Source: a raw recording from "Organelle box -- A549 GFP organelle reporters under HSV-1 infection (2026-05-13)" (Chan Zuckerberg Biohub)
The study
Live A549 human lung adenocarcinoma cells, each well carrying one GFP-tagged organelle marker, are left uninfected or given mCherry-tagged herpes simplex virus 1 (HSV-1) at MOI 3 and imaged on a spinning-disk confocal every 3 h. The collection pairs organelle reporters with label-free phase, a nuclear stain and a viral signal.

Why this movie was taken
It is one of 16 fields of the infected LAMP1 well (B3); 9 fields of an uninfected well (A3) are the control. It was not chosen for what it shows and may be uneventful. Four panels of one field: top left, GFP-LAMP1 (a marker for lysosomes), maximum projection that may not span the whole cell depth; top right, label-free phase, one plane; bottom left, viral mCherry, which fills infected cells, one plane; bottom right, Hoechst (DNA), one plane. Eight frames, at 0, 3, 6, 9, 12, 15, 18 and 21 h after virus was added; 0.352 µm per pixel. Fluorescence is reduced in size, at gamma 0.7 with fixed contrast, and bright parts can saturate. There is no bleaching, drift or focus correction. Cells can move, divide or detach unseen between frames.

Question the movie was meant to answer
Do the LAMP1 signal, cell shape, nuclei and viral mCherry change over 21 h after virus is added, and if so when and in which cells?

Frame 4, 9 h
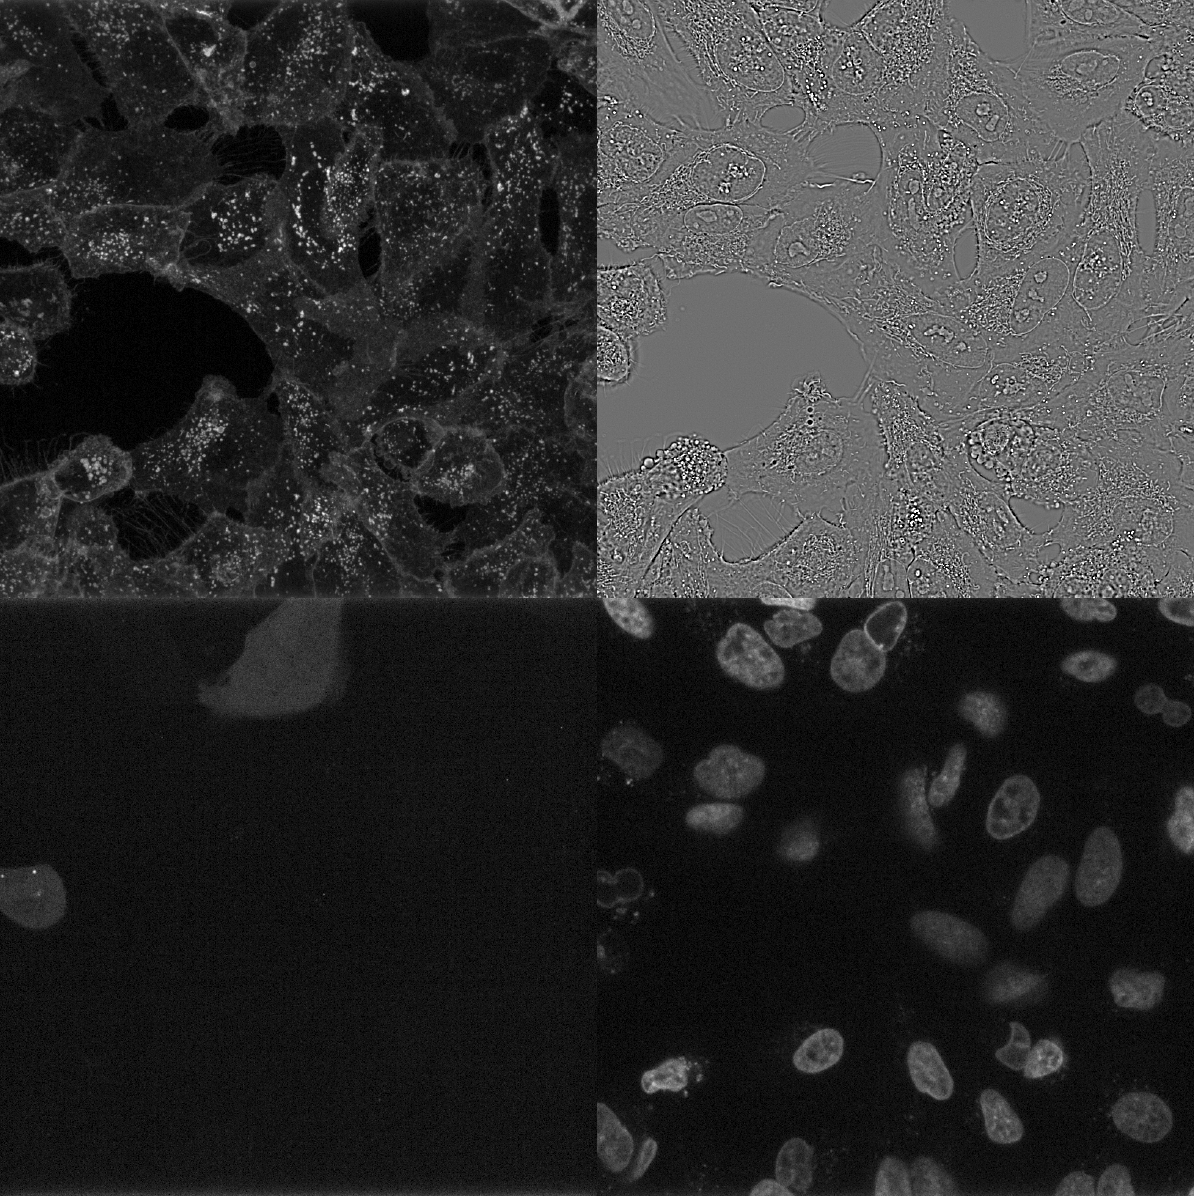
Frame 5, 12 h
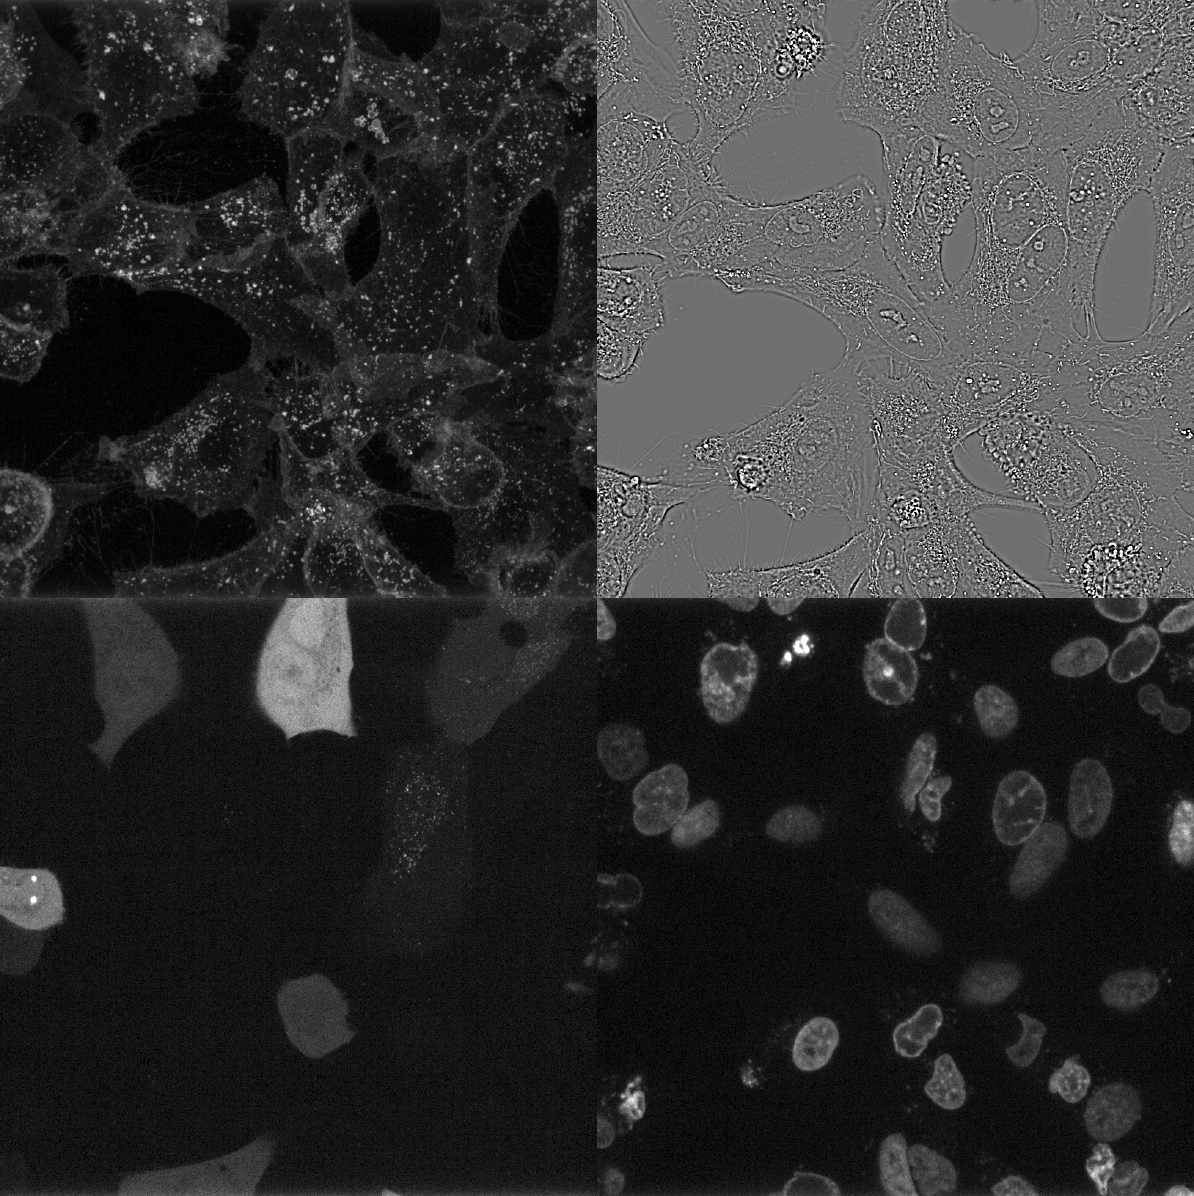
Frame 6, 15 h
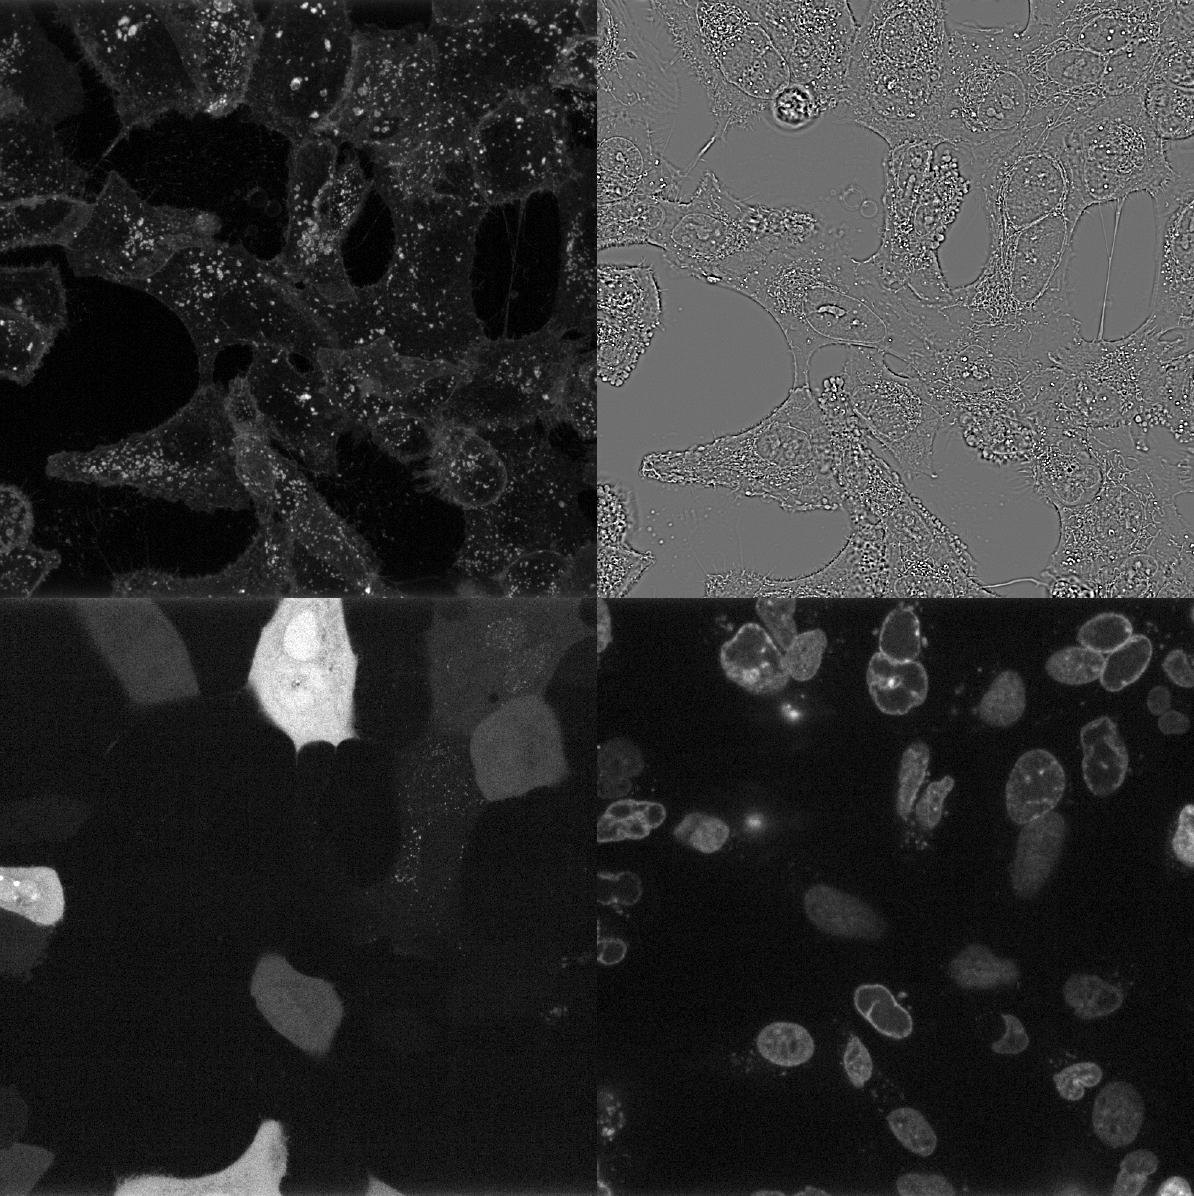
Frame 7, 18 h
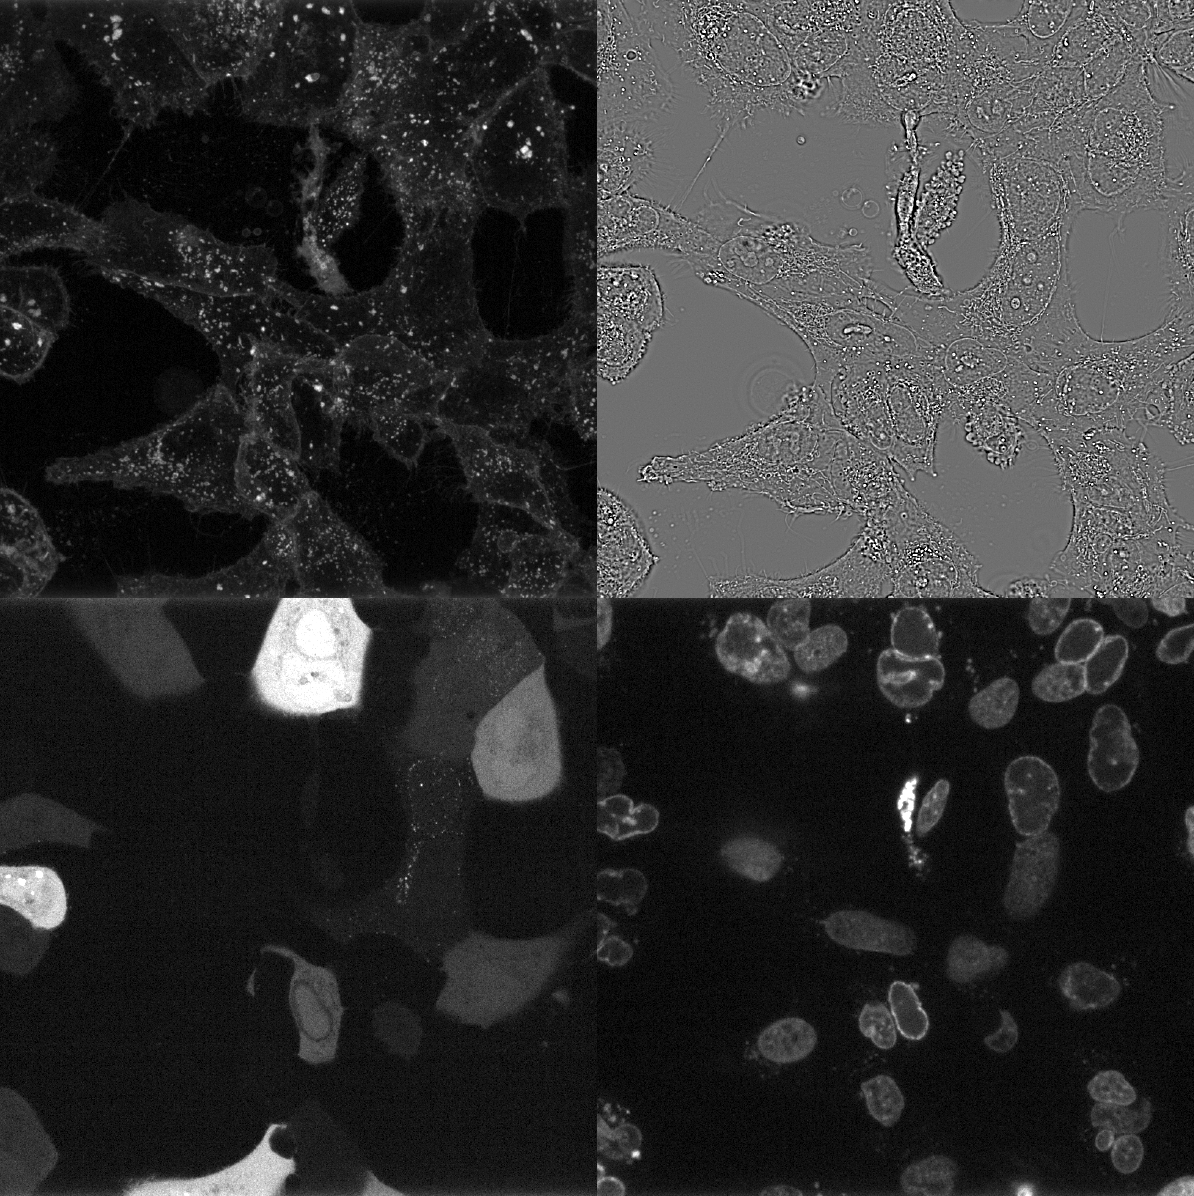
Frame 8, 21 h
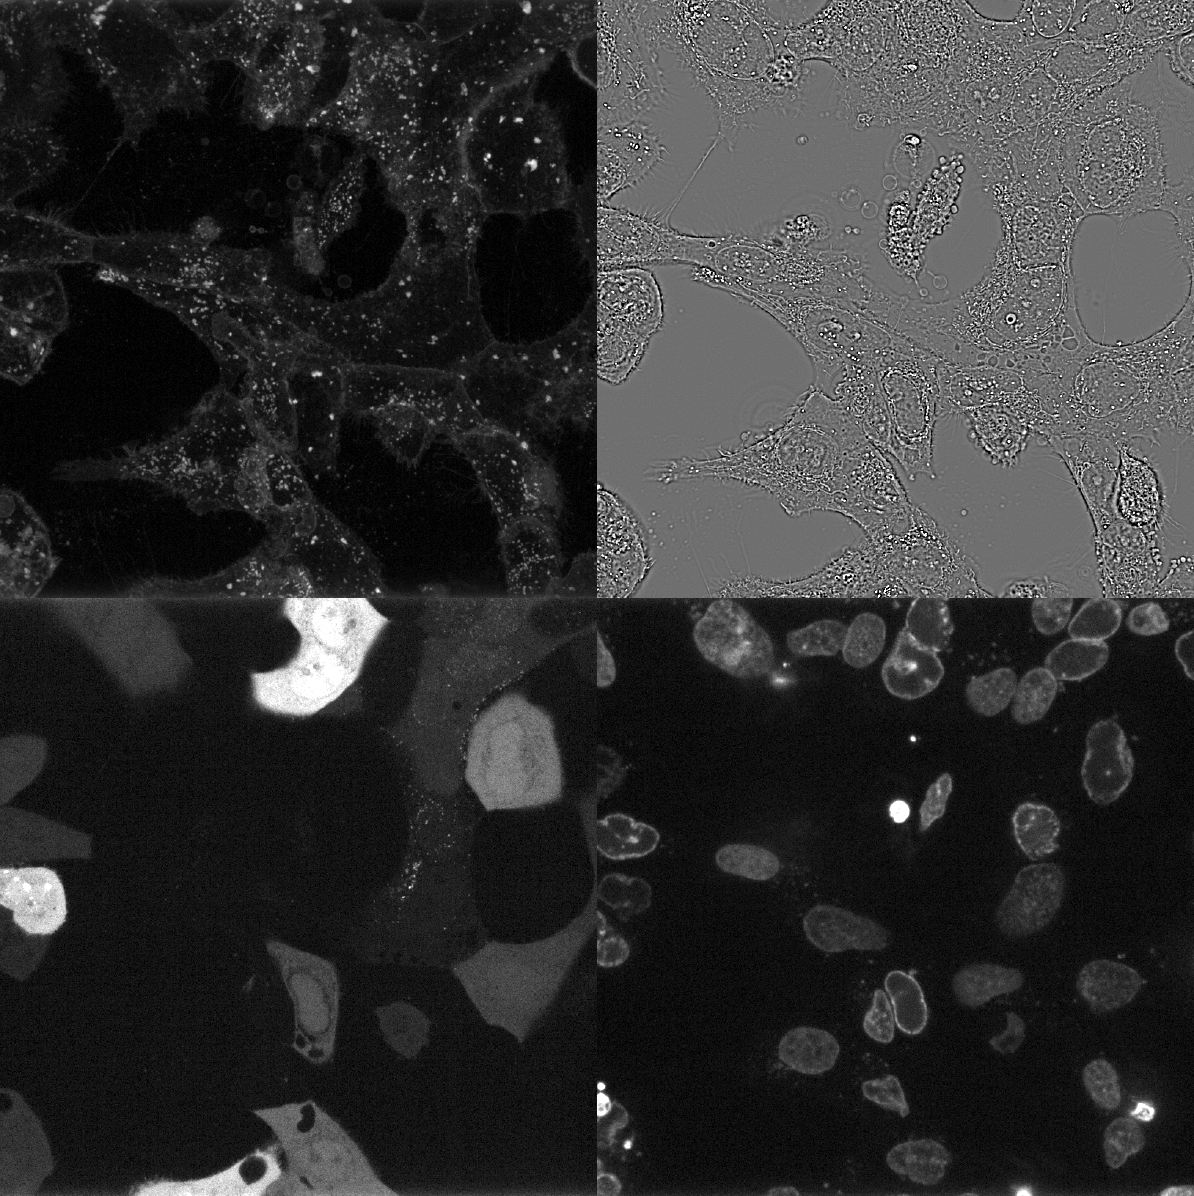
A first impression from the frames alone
Two nuclei sharing one mCherry-filled cytoplasm progress through infection out of step. Seen: at 9 h one nucleus is hollow and rimmed while the other has nearly even chromatin; by 12 h the second has voids too. mCherry stands above the cytoplasm in one nucleus from about 12 to 15 h and in the second only around 18 h. If both nuclei share a cytoplasm, soluble viral proteins should reach both, so a lag suggests that local genome arrival or replication limits chromatin change. Recent fusion of an infected and a less advanced cell would also explain it.

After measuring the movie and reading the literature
Nuclei sharing one herpes-infected cell change out of step
In six of seven herpes-infected lung cells that a tracing script found to have more than one nucleus, one nucleus showed the hollowed-out DNA typical of infection while its neighbour did not yet, probably because cells at different stages of infection had fused, although fusion was actually seen in only one.

What is missing comes first. Hoechst and mCherry are single planes, so focal height cannot be ruled out, and no viral DNA or replication protein was imaged, so the cause of any lag is untested.

HSV-1 replication compartments push host DNA to the nuclear rim (PMC6832731). In the target cell the two nuclei do this at different times. At 9 h the upper is hollow (3.00) and the lower is in uninfected range (1.30; control p95 1.42). At 12 h the lower just passes control p99 (1.65 v 1.63); by 15 h they match (2.23 v 2.05). That 9 h contrast exceeds control neighbours' p95 but not p99. The mCherry timing was partly wrong: the lower nucleus exceeds cytoplasm by 8% at 12 h and 14% at 15 h, the 18 h match is saturated, and about half the gap reflects mCherry avoiding chromatin.

A script grouping nuclei by continuous mCherry found seven multinucleate cells in four infected fields of one well. Six were out of step in at least one frame, 11 of 19 cell-frames in all. It tends to lose touching synchronous nuclei; adding three seen otherwise gives about 6 of 10. Uninfected multinucleate cells were not counted.

Fusion of cells at different stages is the best explanation. It is seen in B_3_13, where two LAMP1-bordered cells at 15 h are one mCherry cell at 18 h with a hollow and an even nucleus. It is likely at the main field's top right, where a weak border at 9 h gives way to a shared outline at 12 h. In the target it is inferred: a border with the neighbouring nucleus at 3 and 6 h, no comparable ridge at 9 h. The neighbour may have withdrawn, and a bright disc on a dim crescent at 6 h could be two stacked nuclei. Bright LAMP1 puncta leave peaks after fusion in both better cases, so the profile alone does not prove it.

Several results cut against a nucleus-by-nucleus clock. In three cells the hollow nucleus later lost its rim, in B_3_10 from 2.38 to 0.88, which suggests focus change or further chromatin change. The three cells with lags of 6 h or more have little mCherry, and in the two with more the laggard progressed.

The nearest paper opened, PMC5671993, reports over 3 h of spread between separate cells. Once cells fuse, the target's lag needs nothing more. Out-of-step nuclei inside one HSV-1 cell were not found in nine searches of open titles and abstracts.

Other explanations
1. Target already binucleate before 9 h, nuclei overlapping in depth, unequal genome delivery (27%). For: at 6 h a sharp bright disc (about 270 units, 52x43 px) on a dim crescent (about 70), as two stacked nuclei could give; disc size near that of the 9 h hollow nucleus. Against: one phase outline, one round LAMP1 shadow, one nucleus at 0-3 h; one tilted nucleus would also do.
2. Focal height (8% for the target, higher for the low-mCherry cells). For: Hoechst is one plane, and rim/interior falls back in three cells: B_3_10 2.38, 2.02, 1.31, 0.88 from 12 to 21 h; B_3_1 2.11, 1.89, 1.74, 1.10, 0.82 from 9 to 21 h; main right-middle 2.12, 1.56, 1.97, 1.38 from 12 to 21 h. A one-way infection clock does not predict that; focus shift or later chromatin change could. Against for the target: both outlines sharp at 9 h, lower nucleus cut at large area (2811 px), and its ratio rises steadily and stays high.
3. Two separate cells, adjacent or overlapping (8%). Against: mCherry continuous over both nuclei at five times.
4. Difference intrinsic to the nuclei, such as size or cell-cycle phase: not separable; lower nucleus 1.7 times the upper in area at 9 h. This remains possible within fusion or rival 1.
5. First reader's limit by local genome arrival or replication: compatible with fusion and rival 1, untested.

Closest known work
Nearest opened: PMC5671993 (passages). Time-lapse of HSV-1 expressing mCherry; onset differs by more than 3 h between cells at MOI 5. Same: asynchrony of this size. Differs: between cells, not between nuclei in one cell. Left as new: the difference persisting inside one shared outline.
PMC6832731 (passages): live imaging shows replication compartments growing as chromatin moves to the rim. Same hollow nucleus; no sister nuclei in passages read.
PMC13556964 (passages): review; cells infected with syncytium-forming HSV-1 fuse with uninfected neighbours. Same fusion route; no out-of-step nuclei in passages read.
PMC6546242 (passages): review of differences between compartments within one nucleus, and genomes that start none.
PMC7948757 (passages): live stages of HSV-1 vary widely between cells.
PMC8537622 (opened): betaherpesvirus syncytia; no match for the asynchrony terms.
Abstracts only: PMC5138200, PMC5378911, PMC9431706.

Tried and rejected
Phase registration gave nonsense shifts and was ignored; LAMP1 gave 0-6 px. Tracing the 9 h hollow nucleus back to 6 h is unsettled: the nucleus across the border and the bright disc are both candidates. Manual ellipses missed the rim at 18-21 h and sat off-centre for the lower nucleus, so a check rim values were replaced by segmentation. Merged-nucleus values (target 18 h; top-right cluster 15 and 18 h) were not used as sister comparisons. Whole-population mCherry counts were dropped because frame-edge glow inflates them (controls up to 37). The grouping script missed the target at 15-21 h, B_3_13 at 21 h (sister distance over its limit) and several synchronous cells by eye. A check was a failed script.

